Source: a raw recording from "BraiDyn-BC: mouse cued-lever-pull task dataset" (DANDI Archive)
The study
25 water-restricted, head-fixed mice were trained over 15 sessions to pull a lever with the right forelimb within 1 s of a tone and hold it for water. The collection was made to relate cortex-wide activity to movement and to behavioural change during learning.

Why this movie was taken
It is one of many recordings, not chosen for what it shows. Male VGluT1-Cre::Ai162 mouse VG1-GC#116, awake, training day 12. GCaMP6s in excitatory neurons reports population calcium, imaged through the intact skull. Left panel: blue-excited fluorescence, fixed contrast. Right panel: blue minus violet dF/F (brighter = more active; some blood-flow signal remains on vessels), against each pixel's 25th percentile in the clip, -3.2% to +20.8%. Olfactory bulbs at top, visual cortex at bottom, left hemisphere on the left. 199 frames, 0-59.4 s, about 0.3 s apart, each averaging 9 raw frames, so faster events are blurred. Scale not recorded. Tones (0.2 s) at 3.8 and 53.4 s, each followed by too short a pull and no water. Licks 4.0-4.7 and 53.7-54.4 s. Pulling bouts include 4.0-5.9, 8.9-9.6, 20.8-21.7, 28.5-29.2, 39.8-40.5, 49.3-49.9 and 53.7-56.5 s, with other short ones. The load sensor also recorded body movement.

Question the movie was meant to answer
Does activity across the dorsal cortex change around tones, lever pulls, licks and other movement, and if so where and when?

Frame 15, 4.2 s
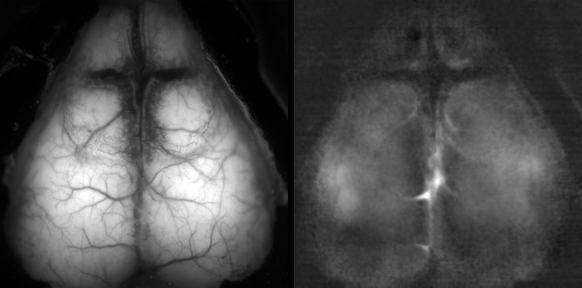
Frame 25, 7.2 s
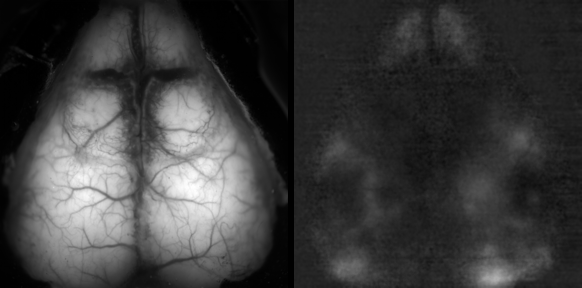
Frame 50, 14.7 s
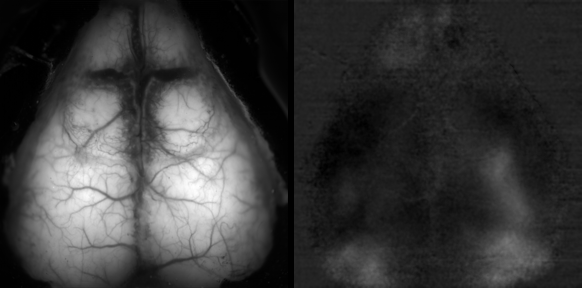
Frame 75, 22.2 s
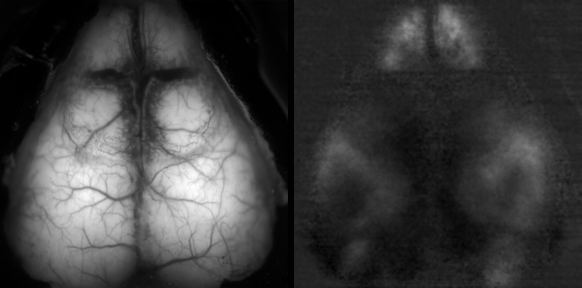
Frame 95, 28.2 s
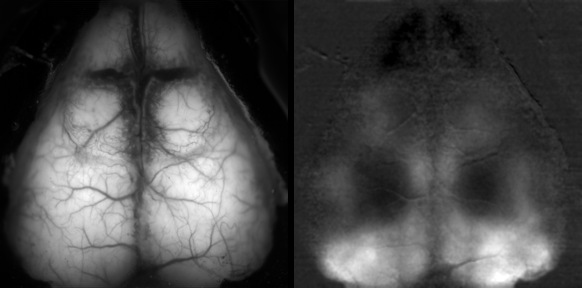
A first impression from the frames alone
The same kind of pull is entered from two different cortical states: lateral-somatosensory-first or visual-first. Seen: lateral somatosensory patches on both sides stand above an otherwise quiet cortex at 3.3, 8.4, 20.1 and 45.6 s, roughly 0.5-0.7 s before pulls at 4.0, 8.9, 20.8 and 46.1 s. Before the pulls at 28.5, 35.1 and 49.3 s the reverse holds: visual cortex is bright and the somatosensory territory is dark (28.2, 34.5, 48.6 s). After onset the routes converge on a similar bulb-and-somatosensory pattern. The summary describes only the visual-first route. Known from other work: whisking and arousal shifts often accompany or precede body movement in mice. Inference: some pulls may follow whisking with the mouse already engaged, while others may follow an abrupt arousal or eye event out of a quiet state. Few events support this, the patches are weak, and the second trial (right visual surge plus a lateral strip at 53.4 s) looks mixed.

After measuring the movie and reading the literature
Two proposed pre-pull brain states overlap
In one mouse's one-minute recording, the outer touch-processing cortex stood out from its neighbour just before 17 of 18 lever pulls, including the three preceded by a large burst in visual cortex, so the pulls do not divide into two alternative starting states; the first part did not hold as a general rule in the other mice.

The reader proposed that pulls start from one of two cortical states, lateral somatosensory first or visual first. First, what could not be tested or failed: no whisker, eye or paw video or pull force was supplied, so causes are untested, and a general lateral pre-pull rise did not survive a quiet-time control in four of six movies.

The ingredients are real. Before 3 of the 4 named lateral pulls (4.0, 20.8, 46.1 s) lateral patches brighten; the fourth, 8.9 s, is misread, as visual cortex is brighter. Before 3 of 3 named visual pulls (28.5, 35.1, 49.3 s) visual cortex surges to about 8-9% above the cortical mean while central somatosensory cortex is dark. The background light is flat.

The "either/or" fails. Before all three visual-first pulls the lateral cortex also stands above its central neighbour, by as much as before the lateral pulls (peaks 3.4, 2.8, 3.7 versus 2.7, 1.2, 3.7, 2.1). Absolute lateral signal rises there too, clearly in two and weakly at 35.1 s, where central dimming does most of the work. The contrast exceeds its quiet median before 17 of 18 pulls. Sorting by both signals gives 5 lateral only, 2 visual only, 4 both, 7 neither. Lateral contrast and visual signal do not trade off: +0.55 overall, +0.37 and not significant without the surge pulls. Referenced to the cortical mean the correlation is -0.38 (p 0.12), but a bright visual cortex raises that mean, so display referencing can exaggerate opposition. The balance of the two signals is no wider before pulls than at shifted times, and 73 pulls in six movies show no two modes. Convergence after onset is weak.

Nine-frame averaging could blur onset, yet dropping the last 0.3 s leaves 16 of 18 pulls above quiet. The lateral rise repeats in one further session of this mouse (11 of 12) but not its day-5 session (6 of 12), nor significantly in three other mice, whose regions were not atlas-aligned. Early face or paw movement is a plausible, untested cause; the source paper reports forepaws and nose moving before pull onset.

Speaking for the reader, visual-rich maps form a cluster beyond a Gaussian null and 3 of 3 surges precede pulls here (p 0.066), but other movies are at chance. At most that is visual-burst versus the rest.

The nearest opened paper, PMC9671502, already describes varied cortex-wide activity before lever pulls; PMC12871110 describes visual and somatosensory motifs near forepaw movement. What remains is a visual burst added to a lateral rise in 3 of 18 pulls of one mouse: ordinary until whole sessions with video are tested.

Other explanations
1. A visual-burst state versus everything else, not versus lateral, about 25%. For: k=2 on 42 pre-pull maps of this mouse gives 9 visual-rich vs 33 others, silhouette 0.48 vs Gaussian 95th percentile 0.39; the three surge maps correlate 0.78-0.91. Against: a heavy tail alone could beat that null; quiet-time maps were 0.33 at k=2 but with a random sample only; k=3 gives 0.23; surges are not reliably pull-locked elsewhere.

2. Two true alternative entry states as proposed, about 5%. For: cross-group map correlation before onset is low (mean 0.07) while within-group is 0.33-0.66 and 0.78-0.91; LS-G vs V-G is weakly negative (-0.38, p 0.12). Against: groups were picked by eye; both signals occur together in 4 of 18, neither in 7 of 18; one of seven examples is misread; no excess spread.

3. Illumination, haemodynamic or processing artefact, about 5%. Vessels stay bright at pulls, correction is partial. Subtracting G lowers LS-G when V is bright, so cortical-mean referencing can itself make the routes look opposite. Nine-frame averaging can blur onset by up to 0.3 s, but dropping the last 0.3 s keeps LS-C raised in this movie (16 of 18, p<0.001). Background is flat at surges.

4. Sound response of auditory/temporal cortex for the lateral patch. Against: starts before the 3.8 s tone and occurs before untoned pulls.

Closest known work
Nearest, PMC9671502 (opened, passages): wide-field imaging before self-initiated lever pulls. Same: cortex-wide activity varies across pulls and becomes more stereotyped towards onset; somatosensory-limb cortex most informative, visual latest. Its PCA without obvious clusters concerned body-movement vectors, not cortical maps. Differs: uncued task, seconds-long window, no lateral-versus-visual sorting. Left as new: only the sub-second visual burst superimposed on a lateral rise, in one mouse.

PMC12871110 (opened, passages): motifs around spontaneous forepaw movement, including a localized visual-cortex burst and a lateral-to-medial somatosensory-to-motor wave (motif 3) correlated with movement at -0.6 s. Differs: no lever, no two-route claim.

PMC12307678 (opened): source data.

Gilad et al. 2018 Neuron: not opened; title seen as reference 8; a lead only.

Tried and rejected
LS-V index, bimodality coefficient, Gaussian mixture: no two modes. LS-G is not raised before pulls against circular shifts (p 0.94 main), but is against quiet windows in the main movie and rec_16130706 (p<0.001, 0.005; 0.16 in rec_16130702; overlapping windows, too liberal).

V-G is raised against shifted times in all three movies of this mouse (p 0.002, 0.015, 0.020), but not against stricter quiet windows in any of six (main p 0.119; the looser version gave main p 0.015). So the average visual rise before pulls is mostly the lack of pull-time suppression.

My own earlier conclusion that a lateral rise repeats in five of six movies was rejected: with quiet-time controls LS-C holds in 2 of 6, both this mouse; LS alone in 1 of 6 (main p 0.007, 0.051 with a 0.3 s gap; rec_16130706 p 0.169); C itself is lower, not significantly, before pulls in all six. LS rises over the last frames in only 6/12, 3/14, 2/10 and 2/7 pulls of the remaining movies.

Map clustering isolates visual-rich windows, not lateral; synthetic two-group control gave silhouette 0.77. LS-C was chosen after viewing the main movie; many tests, uncorrected. ROIs in other mice were not atlas-aligned, so negatives there are weak. Lateral patch as barrel cortex is unregistered.

